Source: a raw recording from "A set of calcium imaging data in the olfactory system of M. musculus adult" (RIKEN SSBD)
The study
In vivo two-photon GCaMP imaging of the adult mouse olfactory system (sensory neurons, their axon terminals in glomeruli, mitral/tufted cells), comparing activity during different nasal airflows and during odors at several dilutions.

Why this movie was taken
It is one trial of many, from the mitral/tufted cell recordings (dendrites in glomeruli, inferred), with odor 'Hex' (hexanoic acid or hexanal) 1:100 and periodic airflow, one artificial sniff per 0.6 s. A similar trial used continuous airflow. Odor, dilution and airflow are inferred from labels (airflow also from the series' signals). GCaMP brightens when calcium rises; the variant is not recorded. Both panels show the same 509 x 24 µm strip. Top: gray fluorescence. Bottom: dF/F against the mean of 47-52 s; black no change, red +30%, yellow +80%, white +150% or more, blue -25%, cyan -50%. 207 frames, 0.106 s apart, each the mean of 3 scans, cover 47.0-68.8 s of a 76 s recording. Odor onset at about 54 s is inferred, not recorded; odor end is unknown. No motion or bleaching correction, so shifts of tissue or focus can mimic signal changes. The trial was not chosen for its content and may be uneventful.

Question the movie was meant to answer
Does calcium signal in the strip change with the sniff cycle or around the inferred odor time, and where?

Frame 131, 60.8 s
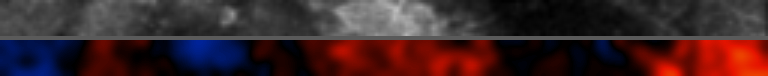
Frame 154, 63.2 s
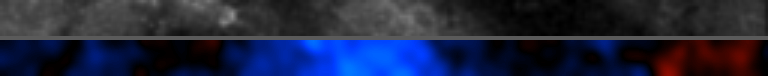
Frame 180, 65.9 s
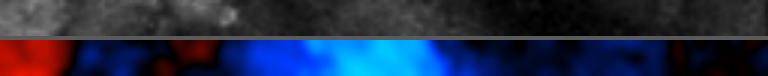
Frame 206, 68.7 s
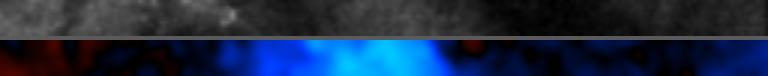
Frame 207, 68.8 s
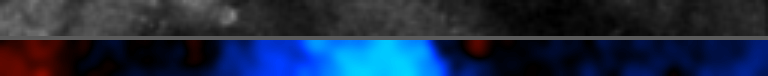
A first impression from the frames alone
The lasting post-odor depression follows the pre-odor airflow-driven territory, not the size of the Hex response. Seen: from about 63 s the main glomerulus falls to about 40-46% below its 47-52 s mean, well under its earlier sniff troughs of 20-25% below, and nearly loses its sniff rhythm. The depressed area, including the weaker flank toward the probable cell body, closely matches the area that swung with each sniff before odor. The neighbour, with the largest Hex response (about 140%), returns near baseline, and the far end (about 120%) slips only about 10% below. Depression therefore does not scale with Hex-evoked calcium. Inference: Hex may silence a tonic plus airflow-driven input that only this receptor's axons had, through axon adaptation, presynaptic GABA inhibition or mitral/tufted hyperpolarisation. The high starting fluorescence may itself have been ongoing calcium.

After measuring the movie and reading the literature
After odor, one glomerulus loses its airflow-driven activity
In one mouse recording, the one glomerulus that followed plain air puffs most strongly became dim and almost stopped following them for at least several seconds after an odor, while a neighbour with an equal or larger odor response returned almost to its starting level and kept most of its rhythm.

What could not be tested comes first. The claim needs many glomeruli, a measure of sensory input and a reference dye; only two trials of one strip were available. The one wider test possible, on the six regions outside the main glomerulus and its flank, went against the general rule: depression there follows mean Hex response (r=0.82 and 0.92) better than airflow drive (0.56 and 0.52).

What is seen in one glomerulus is clear. Before Hex it follows each artificial sniff by about 24% either way. Afterwards its calcium slides to about 45% below the starting level and it keeps 4% of its rhythm, or 9% when corrected for its dimming. The neighbour had the same mean Hex response (63% against 66%) and a larger peak (144% against 100%), yet ended at -3% and kept 70% of its rhythm at nearly the same phase. Sniff-frequency modulation elsewhere shows that airflow continued, although its phase shifted in two regions. The far end, which responds strongly to Hex, also lost most of its weak rhythm. Tissue moved by under 0.1 um.

The continuous-airflow trial repeats the fall, by 26%, followed by the start of recovery. It does not separate the predictors, because there the same glomerulus also has the largest Hex response. Comparing this glomerulus with itself helps: after matching brightness on three regions, its starting level was 0.376 with periodic and 0.259 with continuous airflow, its floors 0.150 and 0.164, its falls 0.226 and 0.095, while its rise to Hex was, if anything, smaller in the periodic trial (0.335 against 0.373). The fall therefore resembles loss of whatever was ongoing. This is one pair of trials, and the periodic baseline was already drifting down.

The simplest inferred cause is adapted or silent sensory neurons. Mitral/tufted inhibition, an insensitive indicator at low calcium, and residual odor posing as airflow remain open. The nearest paper opened links suppressed mitral/tufted calcium to reduced glutamate input (PMC8059884); habituation has been placed in the periphery, and suppression shows in GCaMP only when ongoing activity is high. What remains new is one case: near-complete loss of sniff coupling for at least about 4 s after odor, deeper when airflow had raised the starting level. The source paper could not be read. The next test is to regress depth on pre-odor level, airflow amplitude and mean Hex response across all trials.

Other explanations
1. Sustained Hex response sets the depression, airflow incidental: about 20%. For: n=6 without main and flank r=0.82 periodic, 0.92 continuous; all columns continuous 0.92. Against: neighbour and main have equal mean Hex but -3% vs -45%; larger fall with smaller Hex rise in the two-trial comparison. Both factors may act.
2. M/T after-hyperpolarisation, down-state or GABA inhibition: about 15%; not separable with M/T calcium alone. Literature leans against: suppressed M/T calcium usually comes with suppressed glutamate (PMC8059884); habituation mainly peripheral (PMC4585128).
3. GCaMP threshold: at low calcium the sensor is insensitive, so a moderate drop in input could look like near-complete rhythm loss and a common floor. Untested, about 5% as the sole cause, likely contributes to how complete the loss looks.
4. 'Airflow' drive is residual odor in the line, cross-adapted by Hex: pixels cannot tell; this affects 'mechanosensory', not the observation.
5. Airflow stopped or weakened: about 3%; sniff-frequency signal remains in neighbour and mid and grows at the left end, though with phase shifts at mid and left.
6. Drift, focus, bleaching, blood: about 4%; against; no reference dye.
7. Pre-odor decline continuing: may give up to about 21 points of the periodic depth by linear extrapolation; does not explain rhythm loss 0.193 to 0.010 or the flat-baseline continuous trial.

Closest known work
Nearest: PMC8059884 (opened): paired glutamate and calcium in M/T glomeruli; suppressed M/T calcium goes with glutamate falling below baseline, with OSN adaptation, receptor inhibition or reduced external tufted drive suggested. Same: sub-baseline M/T calcium from lost ongoing drive. Differs: suppression window ends 500 ms after odor; no comparison of post-odor depth with airflow drive in passages read.
PMC4585128 (opened): a 30 s odor lowers later M/T glomerular odor responses for minutes, attributed to the periphery. Differs: tests odor responses, not airflow-driven baseline.
PMC6597857 (opened): suppression is visible in GCaMP only when ongoing activity is high, the floor argument. Differs: inhalation-linked suppression; clean-air responses rare.
PMC13116878 (opened): glomeruli differ in basal, partly airflow-driven calcium. Differs: no seconds-long post-odor depression in passages read.
PMC4254087 (opened): odor inhibition of mitral cells visible only in active periods; single-cell spikes.
PMC3578271, PMC8127944 (opened): no matching result in passages read. Others seen as abstracts only.
Left as new: in one glomerulus, near-complete loss of sniff coupling for at least about 4 s after odor, with a fall that is larger when airflow had raised the pre-odor level.

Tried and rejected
Tissue shift or focus, duplicated frames, saturation, bleaching, stopped airflow tested; rejected as main causes. Spatial match rejected as proof; columns and pixels are dependent, effective n about 4-5 structures. Shared-F0 bias checked with the other trial's airflow map (r=0.91) and offset-free brightness.
Could processing produce it? The 4 um blur can spread main into its flank and edge regions, so the flank is not an independent case. Averaging 3 scans to 0.106 s leaves over 5 frames per 0.6 s sniff and is constant through the movie, so it cannot remove rhythm after odor only. The fixed 47-52 s baseline is high because airflow had raised it, which deepens the percentage fall; the offset makes dim regions look less changed. No projection through depth is stated. The excerpt ends at 68.8 of 76 s, so recovery in the periodic trial is unseen.
Not run because impossible here: other trials and glomeruli, red dye, axon or glutamate imaging, GABA-B block.
Corrected from first draft: the 48% and 106% mean Hex values belonged to the continuous trial; in the periodic trial neighbour and main are 63% and 66%. Absolute Hex levels are not equal after gain matching (0.711 vs 0.632).

